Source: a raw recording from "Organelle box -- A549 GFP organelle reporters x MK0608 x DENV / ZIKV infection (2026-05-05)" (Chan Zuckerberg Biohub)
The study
Live A549 human lung adenocarcinoma cells carrying one GFP organelle marker and one mCherry virus reporter are imaged in 3D on a spinning-disk confocal, with or without dengue or Zika virus, and with MK-0608 (an inhibitor of viral genome replication) or its solvent DMSO.

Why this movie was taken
It is one of 15 fields of well E4, Zika virus with DMSO; the same marker was filmed in uninfected wells with DMSO (E2) or 30 µM MK-0608 (E3). Top left: GFP-SEC61B (endoplasmic reticulum), maximum projection that may not span the whole cell depth. Top right: label-free phase, one plane. Bottom left: mCherry pAL17, a Zika translocation sensor; from general knowledge, such sensors are anchored in the endoplasmic reticulum and are designed to enter the nucleus once cut by the viral protease. Bottom right: merge, GFP green, mCherry magenta. Four frames, at 0, 6, 12 and 18 h after the first; virus was added a few hours before filming, dose not given. 0.353 µm per pixel. Contrast is fixed, gamma 0.7; bright parts can saturate. Bleaching, drift and focus are uncorrected. Cells can move, divide or detach unseen between frames; fields may overlap.

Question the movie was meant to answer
Do the endoplasmic reticulum marker, the sensor's location and cell appearance change over 18 h in the Zika-infected well, and if so when and in which cells?

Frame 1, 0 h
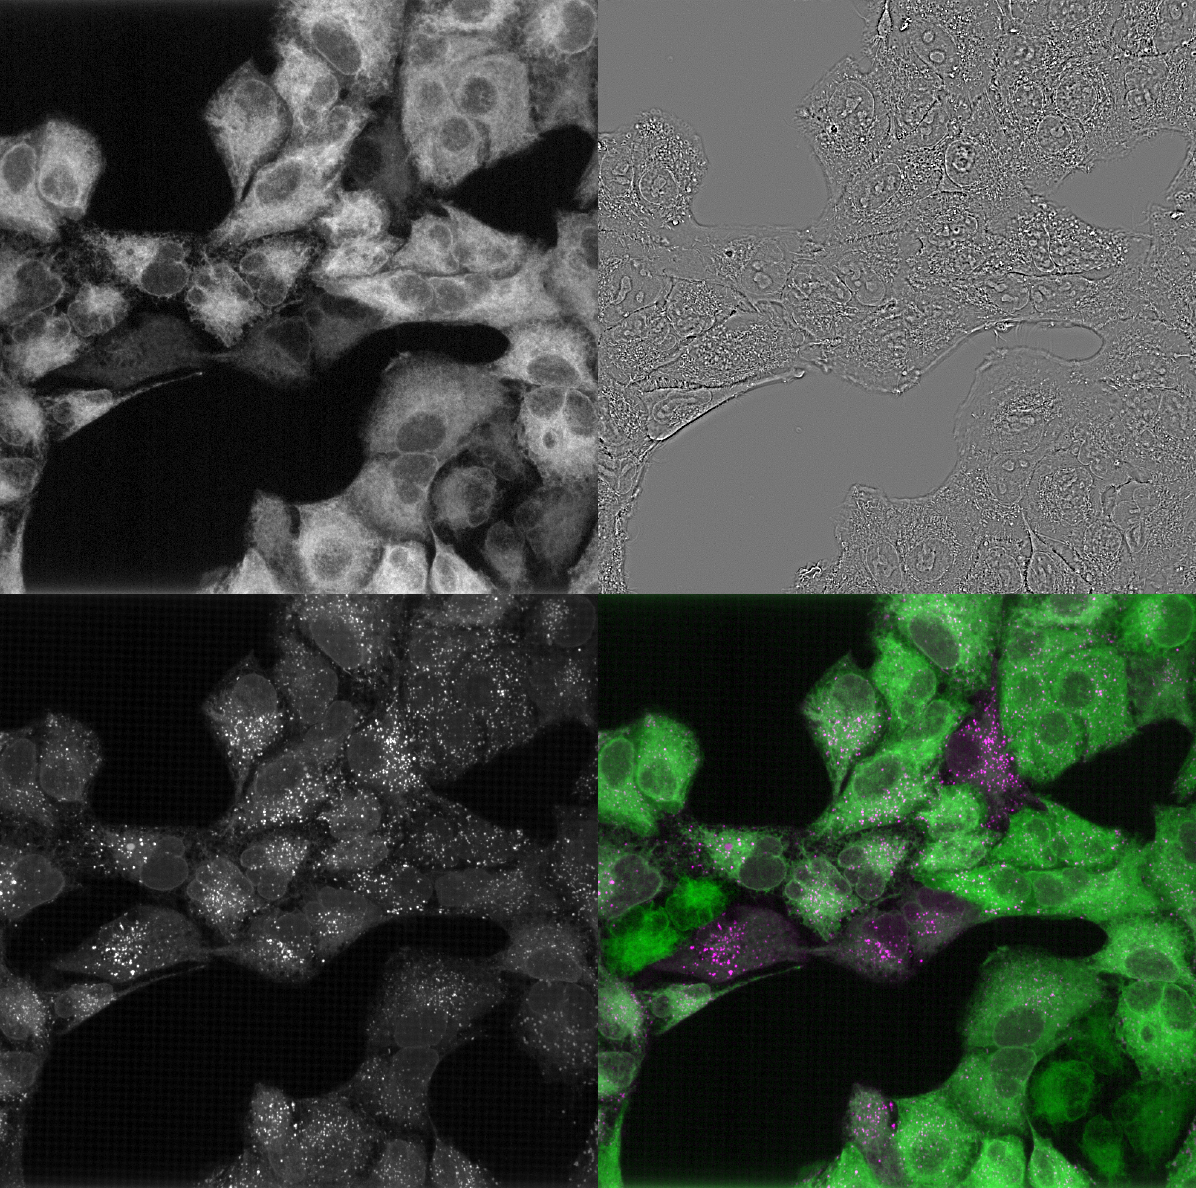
These A549 cells carry SEC61B, a subunit of the ER protein-conducting channel, so GFP marks the membrane where a flavivirus does most of its work. From other studies, Zika RNA is translated at the ER into one polyprotein, cut by host enzymes and the viral NS2B-NS3 protease, while ER membrane is folded into replication compartments. The sensor exploits that protease: uncut, it should stay on the ER; cut, its mCherry part should enter the nucleus. With only DMSO present, replication is not blocked by drug.

At 0 h most cells look healthy: they lie flat in connected islands with clear nucleoli, and SEC61B spreads through the cytoplasm and outlines the nuclear envelope. The sensor shows a dim cytoplasmic and nuclear-rim pool plus bright, often juxtanuclear puncta, probably lysosomes or aggregates holding mCherry. No nucleus is clearly brighter than its cytoplasm, so there is no convincing cleavage yet; faint nuclear signal may come from ER projected above or below.

A few cells left of centre already have compact ER beside indented nuclei with a sparse periphery, which could be early remodelling or ordinary variation. Expression is mosaic: some cells have much sensor but little SEC61B, and others the reverse. Cells with little sensor cannot report infection reliably.

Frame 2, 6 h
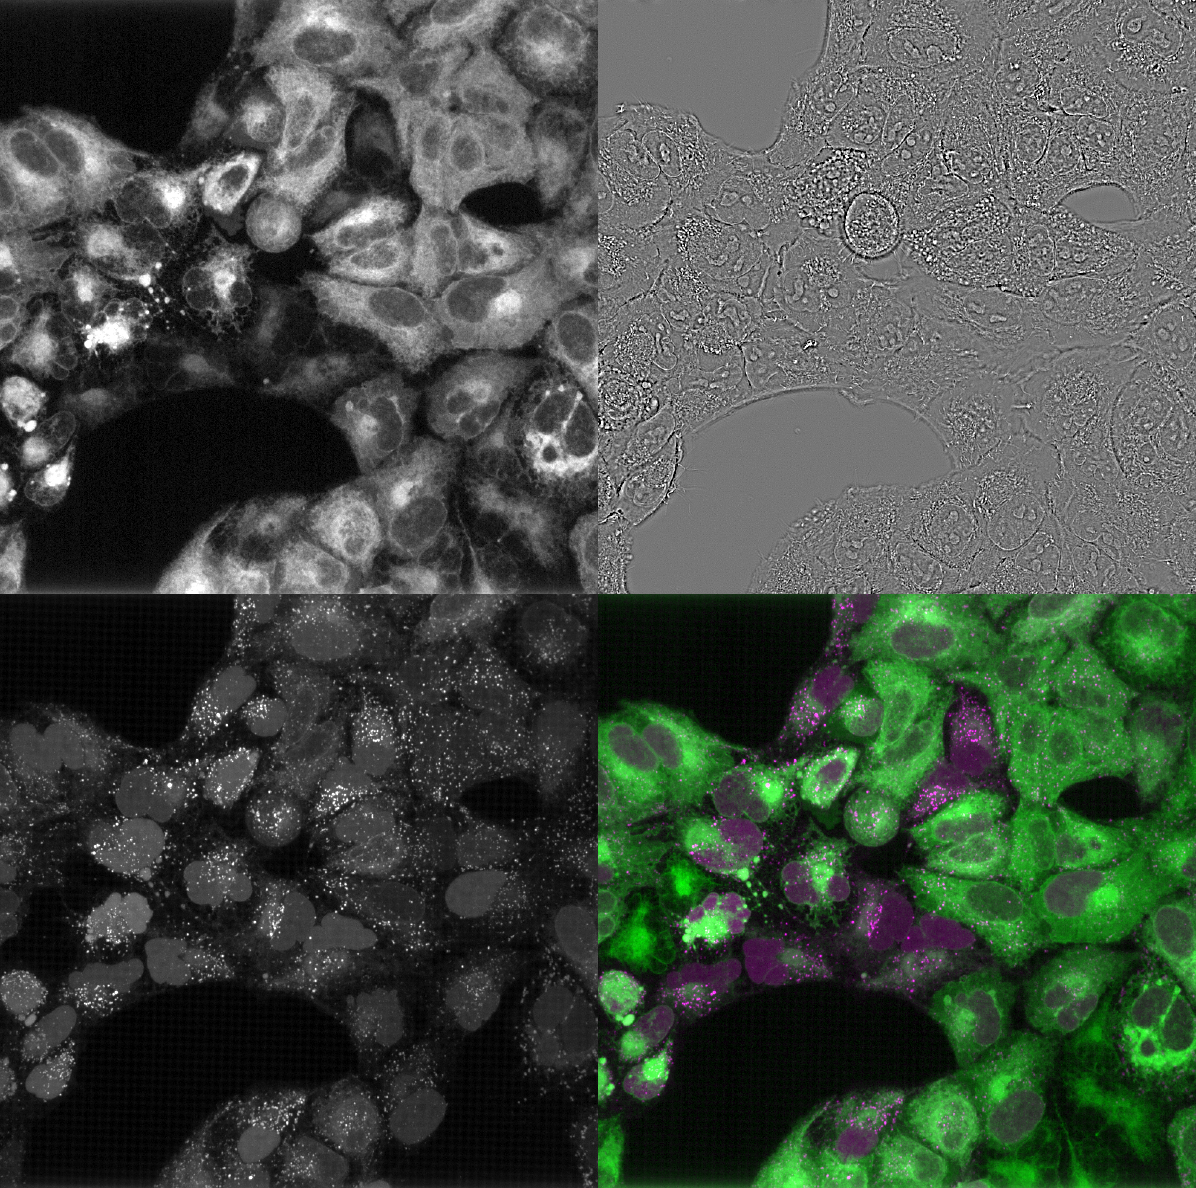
Zika protease now appears active in many cells: by 6 h the sensor has begun to fill nuclei across the left and centre and in scattered cells elsewhere, as expected if NS2B-NS3 has cut it from the ER. The filling is mostly modest: many of these nuclei only match the ER-rich cytoplasm beside them, while a few clearly exceed it. Cells with little SEC61B also have filled nuclei, so GFP bleed-through cannot explain this.

In many of the same cells, the ER has gathered into a dense mass that sits in a nuclear indentation, leaving a thin, net-like periphery. Replication membranes probably collect there, although SEC61B alone cannot identify them. The compact-ER group from 0 h lies where both changes are strongest, but that does not show the 0 h state was already infection: uninfected cells of this line also include some with lobed nuclei and bright juxtanuclear ER. The dense, sharply brighter masses seen now go beyond that variation. Some sensor-poor cells at lower right also have condensed ER, probably infection the sensor misses.

The upper-right island largely keeps spread ER and dim nuclei, so infection is uneven or staggered. One left-hand cell has very bright, clumped ER with SEC61B-positive blobs nearby, suggesting damage; a rounded central cell could be dividing, as rounded cells in the uninfected wells do, or detaching.

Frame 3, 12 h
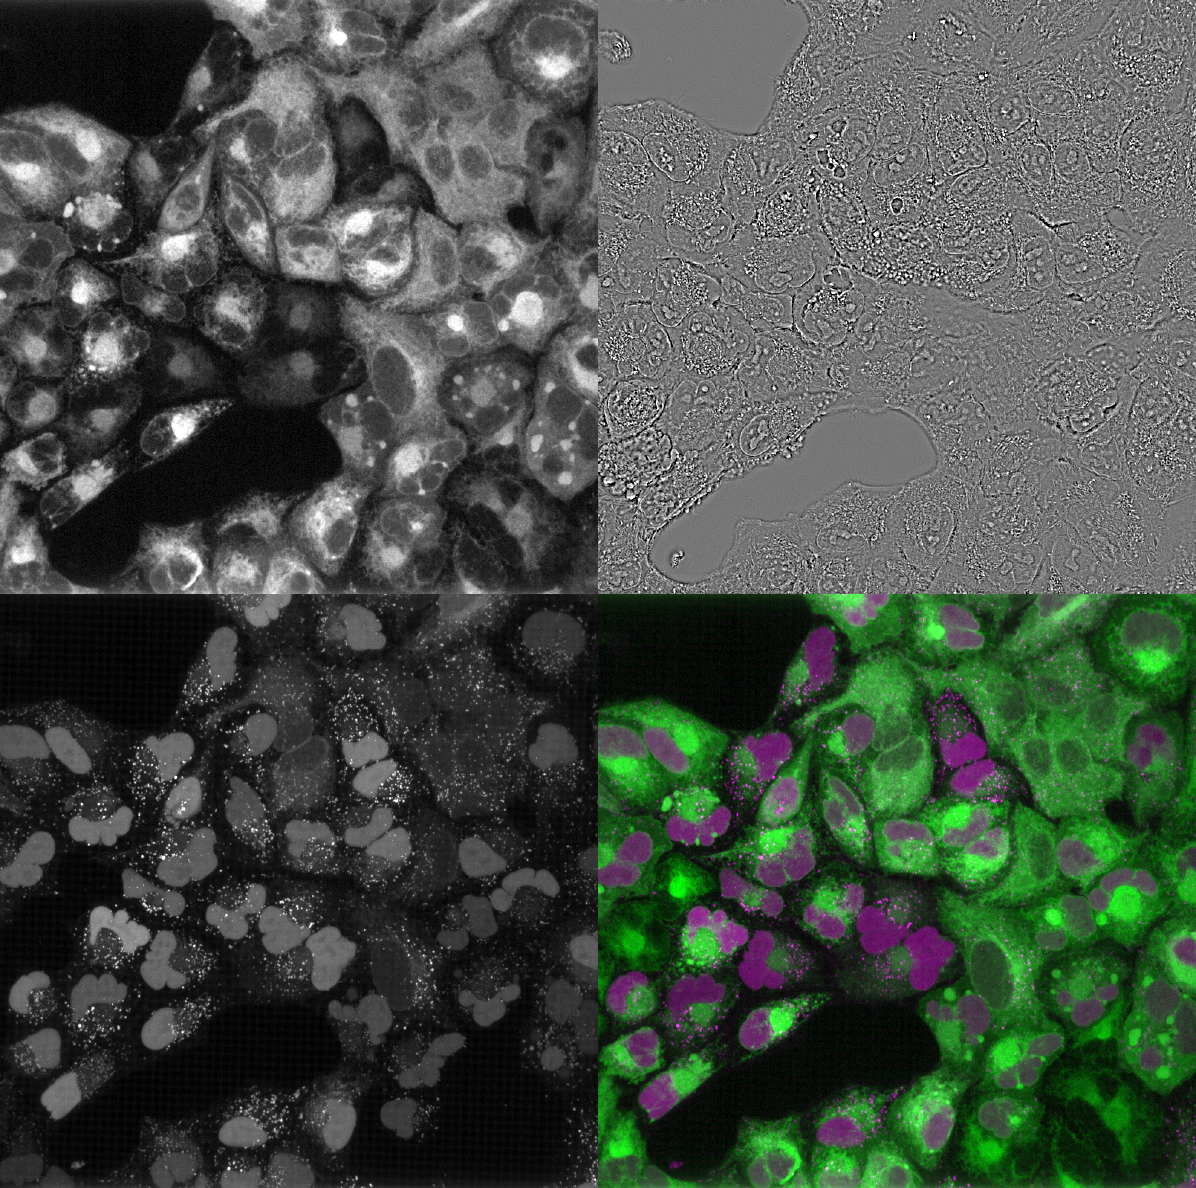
Infection has progressed from patches to most of the field. Sensor-filled nuclei now extend through the right and lower cells; strongly bright ones have risen from about five at 6 h to nearly thirty, so cut mCherry is probably accumulating as NS2B-NS3 keeps working. The upper-left pair shows the transition well: their ER was mostly spread at 6 h, with only slight gathering and modest nuclear sensor, but now has dense juxtanuclear masses beside bright nuclei.

Many nuclei are kidney-shaped or cupped around the ER mass. Lobed nuclei also occur in uninfected cells, so lobing alone is no sign of infection, but the close fit around a dense mass suggests that the mass, or forces gathering it, exaggerates this shape. Several lower-right cells also carry round SEC61B-rich bodies, perhaps packed ER; some still show little sensor signal. The core of the upper-right island and a large cell right of centre keep spread ER and dim nuclei, so they are uninfected, late or resisting. The island's right flank, which had a dim nucleus at 6 h, now has a lobed, sensor-filled one, so this edge is not spared.

Cells remain mostly flat and attached, and the gaps have narrowed, so remodelling precedes widespread death. At the lower left, however, a granular, blebbed body and a rounding cell lie beside infected cells, perhaps the first damage. A cell resembling the clumped left-hand one persists, weakening the suggestion of damage there; the rounded central cell's fate is unclear.

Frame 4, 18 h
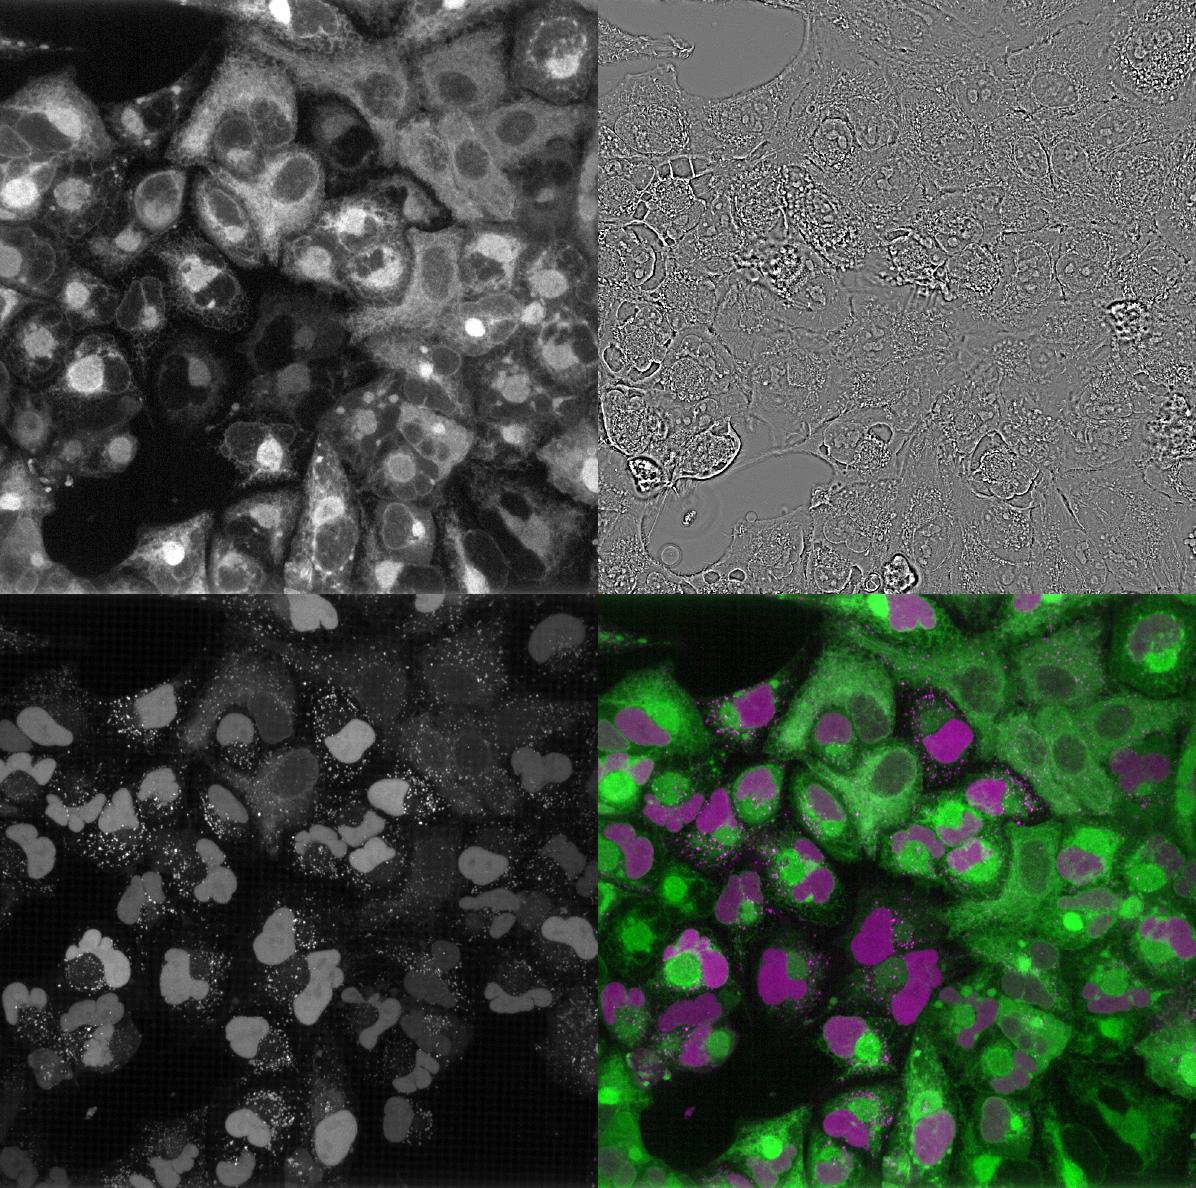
Infection is now deepening within cells more than it spreads to new ones. The number of strongly sensor-bright nuclei hardly rises, to about thirty, but their signal is roughly a quarter higher. The typical sensor level across cell area, mostly cytoplasm, falls by about a fifth, though it does not fall in uninfected fields; the ER-held pool is probably being cut faster than it is replaced.

Many ER masses have become rounder and more sharply bounded. In one left-hand cell, a granular, fragmented mass is now a smooth ball cupped by nuclear lobes, as if replication-modified membrane were being packed together. In a lower-right cell, small SEC61B-rich bodies that were scattered around the main mass are fewer and closer to it, consistent with the merging of ER clusters into one perinuclear compartment reported in Zika-infected HeLa cells (PMC10754076).

The upper-right island's core still has spread ER and dim nuclei beside its converted right flank. In the upper-centre cluster, a sensor-filled nucleus with juxtanuclear ER again sits against unchanged neighbours. Contact with an infected cell is therefore not enough to convert a neighbour quickly; these cells may be resisting, perhaps through interferon, or may have escaped infection. The large spread cell right of centre can no longer be picked out, so late conversion there is possible.

Damage appears more widespread than at 12 h: rounded, strongly granular bodies appear at several sites in phase, lower-left cells have thick, lifted edges, and clear pockets border several left-hand cells. These suggest dying or detaching cells, though their infection history is untraceable. Most cells remain attached, so protease activity and ER remodelling precede any widespread death.

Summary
Zika builds its replication machinery from ER membrane, and its NS2B-NS3 protease cuts the viral polyprotein there. The sensor reports that protease by releasing mCherry into the nucleus, while SEC61B shows how the ER is rearranged. At 0 h most cells had spread ER and no convincing nuclear sensor, though a few left of centre already had compact ER. By 6 h, nuclei across the left and centre had begun to fill with sensor, and many of these cells had a dense ER mass in a nuclear indentation and a thin peripheral network. By 12 h both changes had reached most of the field, including the right and lower cells, and strongly sensor-bright nuclei had risen from about five to nearly thirty. By 18 h few new cells had converted, but nuclei were brighter still, the diffuse sensor pool had faded, and many ER masses had become rounder and more sharply bounded. The core of an upper-right island kept spread ER and dim nuclei throughout, although its right flank converted by 12 h. Most cells stayed attached; a granular, blebbed body and a rounding cell appeared at the lower left by 12 h, and possible damage was more widespread at 18 h.

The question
The movie, with its uninfected controls, answers most of this. The ER marker and the sensor's location change mainly between 0 and 12 h: left and central cells by 6 h, most others by 12 h, with further ER compaction at 18 h. Bleaching would dim nuclei, so it cannot explain their brightening. General appearance changes later and less: most cells remain flat, with local signs of damage from 12 h. One uninfected field with MK-0608 and two with DMSO show no wave of nuclear filling and no dense ER balls over the same 18 h, whereas a second field of the infected well shows both. Attribution to Zika is therefore well supported, although no viral protein or RNA is labelled and each condition is a single well. The timing fits a similar protease reporter in A549 cells, whose nuclear entry was first seen 8 to 9.5 h after infection at high dose (PMC5850402). Six-hour gaps blur the onset, sensor-poor cells are uninformative, and most cells cannot be followed reliably.

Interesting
1. The ER mass and the nucleus fit together. Nuclei cup around the mass, which ends as a smooth ball in some cells. Uninfected cells also have lobed nuclei, some around bright ER, so infection may exaggerate an existing shape rather than create it. The mass may press on the nucleus, or the cytoskeleton may deform it. Evidence from elsewhere is mixed: Zika ER clusters still moved toward the nucleus with microtubules disrupted in HeLa cells (PMC10754076), whereas Zika drew actin, tubulin and vimentin around the nucleus in a SUN2-dependent way (PMC10766649). Labelling double-stranded RNA, NS3 and vimentin, and removing SUN2 or depolymerizing microtubules, would test this.

2. The core of the upper-right island, and single cells touching infected ones, look unchanged while neighbours convert. They could be protected by interferon, lack an entry or replication factor, or simply have escaped infection. A549 cells do mount a RIG-I-dependent interferon response to Zika (PMC7349056). I am confident of the pattern, but not the reason. Viral RNA and interferon-response staining, or blocking interferon signalling with ruxolitinib, would separate these.

3. ER compaction might precede detectable sensor cleavage, since compact ER was present at 0 h where nuclei later filled. This is weak evidence: uninfected fields also contain cells with bright juxtanuclear ER beside lobed nuclei, so ordinary variation is at least as likely. Imaging every 15–30 minutes from virus addition, alongside mock and infected, MK-0608-treated wells, would order the events.

